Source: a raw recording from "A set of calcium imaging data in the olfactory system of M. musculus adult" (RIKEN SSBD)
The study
In vivo two-photon GCaMP imaging of the adult mouse olfactory system (sensory neurons, their axon terminals in glomeruli, and mitral/tufted cells), comparing activity during different kinds of nasal airflow and during odors at several dilutions.

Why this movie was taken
It is one trial of a series pairing guaiacol 1:1000 or acetophenone 1:100 with continuous or periodic airflow. Here the labels indicate guaiacol with continuous airflow instead of sniff pulses; the odor itself may be pulsed. The signal is inferred to come from mitral/tufted dendrites in glomeruli; the GCaMP variant is not recorded. Both panels show the same 509 x 24 µm strip (0.66 µm per pixel, enlarged 3x). Top: fluorescence in gray, lightly smoothed. Bottom: dF/F against the 47-52 s mean, 4 µm blur: black no change, red +30%, yellow +80%, white +150% or more, blue -25%, cyan -50%. There are 207 frames, 0.106 s apart, each the mean of 3 scans, covering 47.0-68.8 s of a 76 s recording. Stimulus times are not recorded; odor onset at about 54 s is inferred from sampled trials of the series. No motion or bleaching correction; detector offset not subtracted.

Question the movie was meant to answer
Does fluorescence along the strip change around the odor period under continuous airflow, and if so where, when and in which direction?

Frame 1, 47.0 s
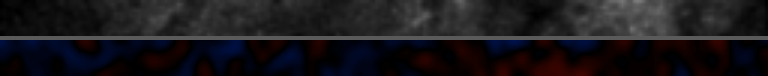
The strip crosses the olfactory bulb's input layer, where sensory axons carrying one receptor type converge on a glomerulus and release glutamate onto the apical tufts of mitral and tufted cells. Depolarised tufts admit calcium, which GCaMP reports as brighter fluorescence; the labelled processes are inferred, not confirmed, to be these tufts. Periglomerular and short-axon cells normally inhibit both the axon terminals and the tufts, so an odor can excite some glomeruli and suppress others. Sniffing usually delivers odor in pulses, and other work shows that many sensory neurons also respond to the pressure of airflow. Continuous flow removes that rhythm, so this trial asks what guaiacol does to the output neurons without it.

The network is at rest before odor, though rest here probably includes ongoing firing and any steady drive from the airflow. Labelled neuropil forms uneven clumps, densest in one broad patch toward one end of the strip, probably one or more glomeruli separated by sparsely labelled gaps. Calcium departs only weakly from its baseline mean, with small rises and falls intermixed and a slightly broader rise beside the densest patch. That could be spontaneous activity, but noise or slight tissue movement would look the same in a single frame.

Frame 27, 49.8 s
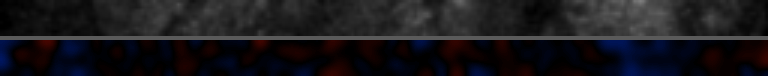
The olfactory bulb remains at rest, with no sustained change in calcium, but the densest patch of neuropil fluctuates as a unit. Its signal rises slightly at about 47.4 s, falls below baseline by 48.0 s, recovers within half a second and is slightly low again at 49.8 s. These swings fill the patch almost to its edges while neighbouring neuropil stays flat or drifts the other way, so uniform flicker in illumination is unlikely. That coherence, and a width of about 70 µm, favour a single glomerulus over several.

Tufts in one glomerulus share sensory input and are coupled electrically and by glutamate spillover, so their resting activity can rise and fall together. Probably that is what shows here, perhaps with some airflow drive, though small shifts in depth could also dim a whole patch. The slight rise noted beside this patch at 47.0 s did not last, so an odor response must outlast or exceed these swings.

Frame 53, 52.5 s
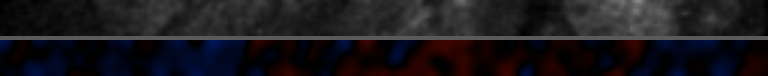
The olfactory bulb is still in its pre-odor state, but a second region now shows a brief patch-wide swing. At 50.2 s a stretch of neuropil about 55 µm wide, well away from the densest patch, rises almost uniformly up to a sharp edge, then falls slightly below baseline by 50.7 s. Its size and edge suggest another glomerulus whose tufts briefly fired together.

The densest glomerulus rises weakly and falls at those same moments, then rises alone at 52.1 s and is back near baseline by 52.5 s. The two patches are therefore not locked together, which fits separate sensory inputs and local tuft coupling, perhaps with occasional shared drive from airflow or breathing. Depth movement cannot be excluded, although the labelled structures keep their positions.

All these rises stay below about +30% and fade within half a second. The one at 52.1 s also precedes the inferred odor onset, so it is probably spontaneous.

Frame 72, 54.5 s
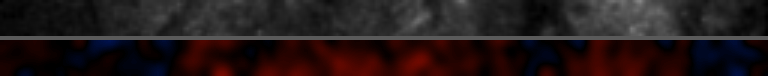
At 54.5 s calcium rises weakly and together across about 200 µm of neuropil in the middle of the strip, and also in the densest glomerulus. This is wider than either patch-sized swing seen before and probably spans several glomeruli. It comes about half a second after the inferred odor onset, so guaiacol may be starting to drive sensory axons and, through them, the tufts. The rise is not uniform: it is strongest mid-strip, while neuropil at the far edge of the densest glomerulus stays slightly low, which argues against a simple change in illumination.

It is still below about +30% and appears in only one frame; the central neuropil was near baseline at 54.2 s. Shared airflow drive, breathing or a small depth shift remain possible. Just before, the densest glomerulus dipped at 53.1 and 53.9 s; a neighbouring region dipped with it the first time but rose the second, so resting swings continued up to this point. Persistence will decide whether this is odor.

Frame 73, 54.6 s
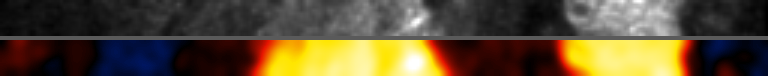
Guaiacol has very probably now reached the sensory axons, and two glomerular territories switch on together. Within one 0.1 s frame, calcium jumps from below +30% to about +80-120% across the densest glomerulus and about 120 µm of mid-strip neuropil, with a spot near +150% at one edge of the latter. Such a steep, territory-wide rise probably reflects synchronous glutamate release onto tufts, amplified by their coupling; external tufted cells are known to drive such bursts in other preparations.

The activity stops at sharp edges. The stretch between the two territories stays near baseline, so guaiacol appears to recruit particular receptor inputs. One patch about 45 µm wide, separated from mid-strip by about 60 µm of unresponsive neuropil, dips uniformly to about -7%. That is just outside its own resting swings, so suppression may be starting there, but one frame cannot settle it.

Labelled structures brighten in place, so movement is unlikely. The strong central response is narrower than the broad 54.5 s rise. It is still wider than a typical mouse glomerulus, whose median effective diameter is about 78 µm (PMC12686850), so it is perhaps one large glomerulus or two adjacent ones.

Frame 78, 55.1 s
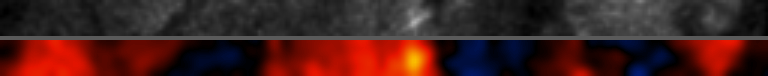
Guaiacol's first burst peaks and collapses within half a second, while other territories follow in sequence. Both driven territories reach about +150% in places at 54.7 s. The densest glomerulus then falls nearly to baseline by 55.1 s, whereas mid-strip tufts decay more slowly, with one bright process still near +60%. Feedback inhibition by periglomerular cells, intrinsic burst termination or a drop in sensory drive could end the burst. Dark unlabelled spots hold their places, so movement is unlikely.

The 45 µm patch beyond the unresponsive gap deepens to about -15% by 54.8 s and recovers as the burst wanes, so its low at 54.6 s now looks like real suppression. Lateral inhibition could cause it, but so could lost excitatory drive: imaging of glutamate and calcium together found that suppressed mitral and tufted responses nearly always came with less glutamate (PMC8059884). The patch directly beside mid-strip behaves differently, rising to about +17% at the peak before returning to baseline.

From 55.0 s, calcium rises by about 20-25% in neuropil at the far end, and slightly less outside the densest glomerulus. These territories were near baseline during the burst, so weaker or slower sensory input is more likely than rebound from inhibition. The suppressed patch also turns positive, to about +12%, at 55.1 s.

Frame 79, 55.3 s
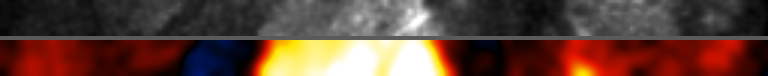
Mid-strip tufts fire a second burst about 0.6 s after the first, and the densest glomerulus lags behind. Within one 0.1 s frame calcium climbs from about +20-40% to above +100% across the same 120 µm territory, exceeding +150% over much of one half, so this burst is probably at least as strong as the first. The densest glomerulus has risen only to about +15%, apart from a small spot near +80% at its edge facing mid-strip, perhaps a few tufts or a neighbouring process. Both territories switched on together at 54.6 s, so this glomerulus is now probably slowed by adaptation or inhibition, or its input arrives later.

Continuous flow evidently does not make the output steady. Pulsed odor, breathing or intrinsic tuft bursting could set the rhythm.

The patch suppressed during the first burst does not dip below baseline this time; it stays near +10%. A different patch, directly beside mid-strip, sits about 5% low, hardly beyond its resting swings. Suppression therefore does not simply repeat with each burst. The later-rising outer territories hold or weaken, so they do not follow this burst.

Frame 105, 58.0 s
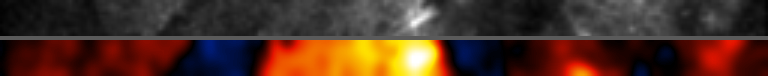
Guaiacol drives the mid-strip tufts in a regular train of bursts, while the densest glomerulus swings between excitation and suppression. Mid-strip calcium climbs past +130-150% four more times, starting near 55.8, 56.4, 57.0 and 57.6 s, and falls between bursts to about +30-45% without returning to baseline, easing again by 58.0 s. Fast bursts therefore ride on a raised level. The interval is 0.6 s throughout. Burst times agree within about 0.1 s in other continuous-flow trials of this series, even with acetophenone, so externally timed odor pulses explain the rhythm better than breathing or intrinsic tuft bursting.

The densest glomerulus joins every burst about 0.1 s late, and its peaks shrink from about +50% to +30%. In the troughs it drops to about -10 to -17%, lower than its usual resting swings. Fading sensory drive, periglomerular inhibition between bursts, or both could do this. Its small edge spot and the territory outside it stay raised, so depth movement is unlikely to be the whole cause.

The patch beside mid-strip stays slightly low, mostly by 2-9%, in both bursts and troughs. The far end and the patch suppressed at odor onset now rise to about +15-20% in the troughs and fade during bursts.

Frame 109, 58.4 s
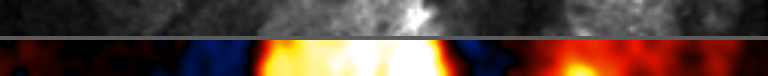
Mid-strip tufts fire another burst, and the densest glomerulus again follows about 0.1 s later. At 58.1 s both reach a trough: mid-strip calcium falls to about +30% and the densest glomerulus to about -16%. By 58.2 s mid-strip tufts are back to about +110% while the densest glomerulus is still suppressed; by 58.3 s they reach +150% over much of their territory, and the glomerulus turns positive, reaching about +25-30% at 58.4 s. In mouse bulb interneurons, odor onset times differ by up to about 150 ms and depend mainly on the glomerulus (PMC6397951), so a later sensory input is plausible. Local inhibition that must first be overcome would look similar, and a small depth shift cannot be excluded.

The patch beside mid-strip is about 10% low in the trough and 3-7% low in the burst, favouring weak sustained inhibition or reduced tonic input over burst-locked inhibition. Farther out, the far-end neuropil and the patch suppressed at odor onset are raised by about 15-20% in the trough and fade towards baseline as the burst peaks. Their activity runs opposite to mid-strip, perhaps through different input timing or lateral inhibition.

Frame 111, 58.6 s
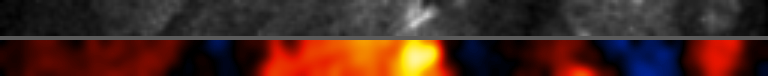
The mid-strip burst ends as fast as it began, and the densest glomerulus swings back towards suppression. Mid-strip calcium falls from about +125% to +40% in 0.2 s, while one bright process stays near +100%, probably because its tufts responded more strongly. The whole glomerulus loses calcium together, by roughly 30-40 percentage points, but from different levels. Its side away from mid-strip had been least excited and reaches about -10% by 58.6 s, while the side facing mid-strip and its edge spot remain raised. Local periglomerular inhibition or falling sensory drive could end the burst. The graded amplitude suggests that tufts on the facing side get stronger drive, or that the patch holds two inputs.

The territory outside it rises to about +25%, and the far-end neuropil climbs weakly as the burst wanes, repeating the order at 55.0 s. These opposite changes argue against simple whole-field dimming and suggest different input timing or release from inhibition. The patch beside mid-strip also moves towards baseline.

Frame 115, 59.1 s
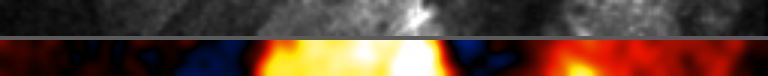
The mid-strip tufts fire again about 0.6 s after the burst that began near 58.2 s, and the same sequence repeats. Mid-strip calcium bottoms at about +40% at 58.7 s, reaches +150% over much of the territory by 58.9 s, and is already easing at 59.1 s. The densest glomerulus reaches about -20% at 58.7 s, is still slightly below rest when mid-strip approaches its peak, and turns to about +20-25% only at 59.0-59.1 s. The repeated one-frame lag makes a real difference in input timing or escape from inhibition more likely.

Its edge spot rises slightly sooner, at 58.9 s, so these tufts probably receive stronger or earlier drive, or belong to a neighbouring input.

The far-end neuropil and the patch suppressed at odor onset peak in the trough and fade during the burst, again opposite to mid-strip, so a depth shift alone cannot explain the cycle. The 0.6 s interval is the same as in every earlier cycle, which again fits timed odor pulses better than free-running tuft bursts.

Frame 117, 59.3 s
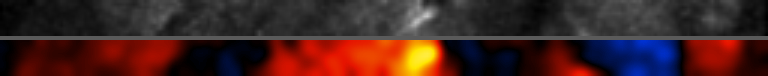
The mid-strip burst switches off and the densest glomerulus returns to suppression, about 0.6 s after the same step at 58.6 s. Mid-strip calcium falls from roughly +80-150% to +30% in 0.2 s, and the bright process again stays highest, near +80%. Its tufts probably get the strongest drive.

The glomerulus was excited only briefly: from about +26% at 59.1 s it nears baseline at 59.2 s and reaches about -12% at 59.3 s. Going below rest means tonic calcium entry is being cut, probably by a pause in sensory input, periglomerular inhibition or both. Its edge spot fades too but remains raised, as does the territory outside it, so the suppression is confined to this glomerulus.

Far-end neuropil climbs to about +8% as the burst wanes, and the patch suppressed at odor onset to about +16%. The repeated antiphase fits a shared rhythm reaching glomeruli with different delays, though rhythmic depth movement cannot be fully excluded.

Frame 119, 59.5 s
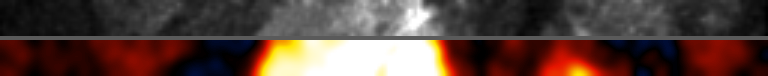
The mid-strip tufts start another burst while the densest glomerulus is still suppressed, so the staggered sequence runs again. Mid-strip calcium climbs from about +30% to +70% at 59.4 s, then reaches +150% over most of the territory at 59.5 s. The glomerulus stays at about -15% through the first step and only returns to near baseline at the second. Its edge spot again leads it slightly, reaching about +75%. Sensory drive probably arrives later here, or must first overcome periglomerular inhibition.

The territory outside the glomerulus and the farther patch strengthen slightly at 59.4 s, then fade as mid-strip peaks. They are therefore delayed past the trough rather than strictly antiphase, and the mixed directions argue against a depth shift alone.

Mid-strip troughs at 58.1, 58.7 and 59.3 s keep the cycle at 0.6 s. In the periodic-airflow trials of this series an artificial sniff also comes every 0.6 s, so odor pulses timed like those sniffs are a likely source. Breathing and independent tuft bursting are less likely.

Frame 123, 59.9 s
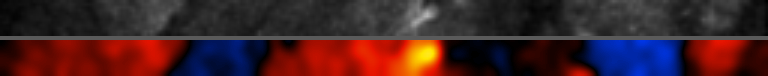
Another full cycle ends with both territories shutting down together, although the densest glomerulus joined late. Mid-strip calcium stays near +130-150% until 59.6 s, then falls to about +20-25% by 59.9 s, with the bright process again highest at about +60-80%. The glomerulus reaches only about +20% at 59.6-59.7 s, then drops below rest to about -17%. A late start but nearly shared end leaves it a short window of excitation. Probably the common drive ends for both, and local inhibition or lost tonic input then pushes this glomerulus below baseline.

The territory outside it stays raised, the farther patch climbs to about +20% and the far end to about +15% as the burst fades, so a uniform depth shift cannot explain the pattern. The trough again comes about 0.6 s after the last, supporting a shared rhythm.

The patch beside mid-strip is about 8% low instead of near baseline as at 58.6 and 59.3 s, so its recovery is not a fixed part of the cycle.

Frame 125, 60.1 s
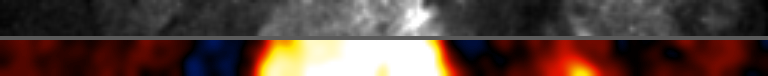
The mid-strip tufts fire a tenth burst on the 0.6 s rhythm, and the densest glomerulus again escapes suppression one step behind them. Mid-strip calcium jumps from about +20-25% to +100% at 60.0 s, led by the bright process, and reaches +150% over most of the territory at 60.1 s. About 5.5 s after the first burst, sensory drive is evidently still strong, although the peak rise in fluorescence, which the +150% ceiling hides, is about 14% smaller than in the second burst. That fits modest adaptation.

The glomerulus stays at about -15% during the first step, then returns to roughly baseline within one frame. Its side facing mid-strip leads, reaching about +35% around the edge spot near +80%, while the rest only reaches rest level. This was also the more active side at 58.6 s, so its tufts probably receive stronger drive, or belong partly to a second input.

The territory outside it, the far end and the farther patch fade as the burst builds. The patch beside mid-strip stays slightly low, so its suppression still does not track the bursts.

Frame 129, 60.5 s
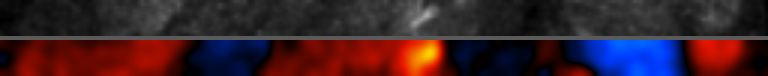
The tenth burst ends and the densest glomerulus is pushed back below rest, but its excitation was the weakest of the whole train. It reaches only about +15% at 60.2 s, compared with about +26% at 58.4 and 59.1 s and +22% at 59.7 s, then falls to about -25% by 60.5 s. The sensory drive to it is probably adapting, or local inhibition is building up.

Mid-strip calcium falls from about +130-150% to about +15%, with the bright process still highest, near +50-75%. This trough again comes about 0.6 s after the last, but is the lowest since the first burst. Burst peaks have shrunk only modestly, so the tonic part of the drive may be waning first.

The territory outside the glomerulus stays near +20% as its neighbour is suppressed, and the farther patch and far end rise to about +15-18%. This confirms their late-cycle activation and rules out uniform dimming. The patch beside mid-strip is about 5% low.

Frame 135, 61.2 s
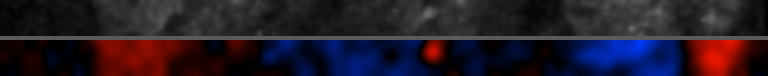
Guaiacol's pulsed drive to the mid-strip tufts has probably ended: the burst due at about 60.6 s never comes. Mid-strip calcium instead slides from about +15% to baseline by 60.8-60.9 s and is about 6% below rest at 61.2 s, so the tonic elevation is lost too. The bright process fades smoothly from about +75% to +30%, probably residual calcium and GCaMP decay. Breathing or airflow alone evidently does not sustain these bursts; odor, or tufts still responsive to it, is needed.

The densest glomerulus sinks to about -30% at 60.7 s, its deepest yet, stays near there until 61.1 s, then eases to about -13%. Its suppression deepens when the next burst fails, favouring lost sensory drive or slow inhibition over inhibition renewed each cycle. The patch beside mid-strip returns to baseline, as expected if mid-strip activity had weakly suppressed it.

The territory outside the glomerulus holds at about +20-30%, and the 45 µm patch that was suppressed at odor onset at about +15-20%, while the far end beyond it returns to baseline. The first two now look like slow, sustained responses that the bursts interrupted. In periodic-airflow trials both swing strongly with the airflow before odor, so airflow-linked input probably contributes to them.

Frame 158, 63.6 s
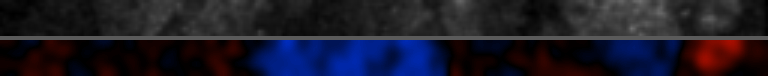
With guaiacol's rhythmic drive gone, the mid-strip tufts sink into lasting suppression instead of simply returning to rest. Calcium across about 120 µm, closely matching the burst territory, settles at about -12% and stays there through 63.6 s with no new bursts. The bright process loses most of its residual rise by 61.6 s and joins this low, reaching about -15%. Adapted sensory axons delivering less tonic drive, calcium-dependent potassium currents or slow inhibition could all cause it.

The neighbouring patch, slightly low during odor, instead rises briefly to about +13% at 62.0 s, then fades towards baseline. That fits release from lateral inhibition, but its resting swings reached +9%, so spontaneous activity is possible. The farther patch fades from about +15% to baseline.

The densest glomerulus fluctuates rather than recovering: about -19% at 61.6 s, -5% at 62.2 s, -19% again at 62.6 s and -6% at 63.6 s. The territory outside it fades from about +20-25% to +12%, so this input or its tuft activity outlasts the bursts by about 3 s.

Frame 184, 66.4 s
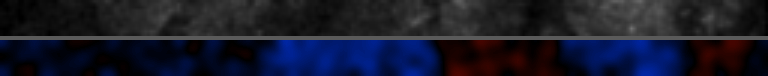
The burst-driven glomeruli have still not recovered, so guaiacol leaves suppression that lasts well beyond the bursts. Mid-strip calcium stays near -12% across its whole territory, perhaps easing slightly after 65 s, about 5 s after it first fell below rest. Such persistence favours adapted sensory axons or reduced tonic firing over brief synaptic inhibition. Neighbouring neuropil stays within a few percent of baseline or above it, so slow bleaching adds little.

The densest glomerulus wavers around its low level, nearing baseline at 65.0-65.1 s, falling to about -17% at 65.9 s and easing to about -10% at 66.4 s. Resting-type swings are probably riding on the suppression.

The territory outside it fades from about +14% to +4%, so its slow response is finally ending.

The patch beside mid-strip rises to about +14% at 65.0 s and fades by 66.4 s, along with a weaker rise on mid-strip's other side. This late rise weakens release from inhibition as the explanation for 62.0 s; spontaneous or shared drive could suffice.

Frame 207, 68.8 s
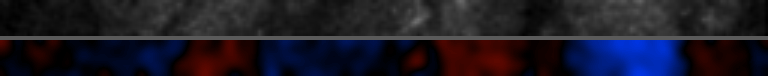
Suppression left by guaiacol is only partly lifting as the movie ends. Mid-strip tufts ease from about -12% to roughly -5% without a new burst, and the bright process hovers around baseline from 67.5 s. A slow return over about 8 s fits recovering sensory axons or tonic firing.

The densest glomerulus behaves differently: it stays low, reaches baseline across its width at 68.3-68.5 s, then falls to about -17% by 68.8 s while its neighbours barely change. Its tufts can evidently still regain resting calcium, so bleaching does not explain its low. Spontaneous input probably lifts them briefly, although a local depth shift is possible.

The patch beside mid-strip peaks again near +13% at 67.3 s, and neuropil on mid-strip's other side at about +14% just before, strengthening spontaneous or shared drive over release from inhibition. The territory outside the glomerulus stays within about 10% of baseline, so its slow response is essentially over.

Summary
In each glomerulus, sensory axons carrying one receptor type drive mitral and tufted cell tufts, here the inferred source of the calcium signal, while local interneurons can inhibit both. From 47.0 to about 54.4 s the network rested, with brief patch-wide swings of about 10%. At 54.6 s, soon after the inferred guaiacol onset, a mid-strip territory about 120 µm wide and the densest glomerulus switched on together, peaking near +150% at 54.7 s. Mid-strip tufts then burst every 0.6 s, ten times in all, the last starting at 60.0 s, and never fell to rest between bursts. The densest glomerulus followed each later burst about 0.1 s late, with peaks shrinking from about +60% to +15% and troughs deepening to about -25%. A 45 µm patch farther off dipped to about -15% during the first burst, then rose slowly. Slower rises also appeared at the far end and outside the densest glomerulus. The burst due at 60.6 s failed. The densest glomerulus dropped to about -30%, and mid-strip calcium settled at about -12% by 63.6 s, recovering only partly by 68.8 s.

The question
Yes: fluorescence changes strongly around the odor period, in both directions and by territory. Mid-strip tufts rise at 54.6 s, burst until 60.5 s, then fall below baseline (59.1 and 60.1 s against 47.0 and 68.8 s). The densest glomerulus rises, then alternates with suppression. The farther patch is first suppressed, then raised; the patch beside mid-strip is only about 4% low, and slower rises occur at the far end and outside the densest glomerulus (55.1 s). Where, when and which direction are answered clearly. A second guaiacol trial under continuous flow repeats the pattern, though its densest glomerulus bursts more strongly. Acetophenone gives a different one, silencing the densest glomerulus after its first responses, so the pattern depends on odor. Attribution stays partial because stimulus times are unrecorded and no odor-free trial was compared. Flanking structures show no lateral shift; depth movement could distort amplitudes, but opposite changes in neighbouring territories argue against it as the whole cause.

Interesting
1. Bursts recur every 0.6 s despite continuous flow. They start within about 0.1 s of the same times in three other continuous-flow trials, two of them with acetophenone, and no such rhythm precedes or follows them. Breathing or intrinsic bursting would not keep those times, so I am fairly confident that odor is delivered in pulses. Record odor with a photoionization detector to confirm it. With periodic airflow the same rhythm is present before odor, strongest in the farther patch and outside the densest glomerulus, the two territories with slow, sustained responses here. Continuous flow therefore removes the resting airflow rhythm but not the odor-locked one.

2. The densest glomerulus rises about 0.1 s after mid-strip from the second burst on, and its response fades while mid-strip's barely does. Onset times in bulb interneurons differ between glomeruli by up to about 150 ms (PMC6397951), so later input is plausible. Adaptation or periglomerular inhibition could add to it. The lag repeats in the second guaiacol trial and under periodic airflow, so I am sure of it; the mechanism is a guess. Image both territories faster, with axon terminals in a second indicator, and block GABA receptors locally.

3. Mid-strip suppression lasts about 8 s after the last burst and matches the burst territory. Adapted axons, lost tonic firing or slow inhibition could cause it. Elsewhere, suppressed mitral and tufted responses mostly came with reduced glutamate (PMC8059884), which favours lost drive. The second guaiacol trial ends the same way, and unresponsive neuropil drifts by only a few percent, so bleaching adds little. Test with glutamate imaging, odor-free trials and repeated odor pulses at different intervals.

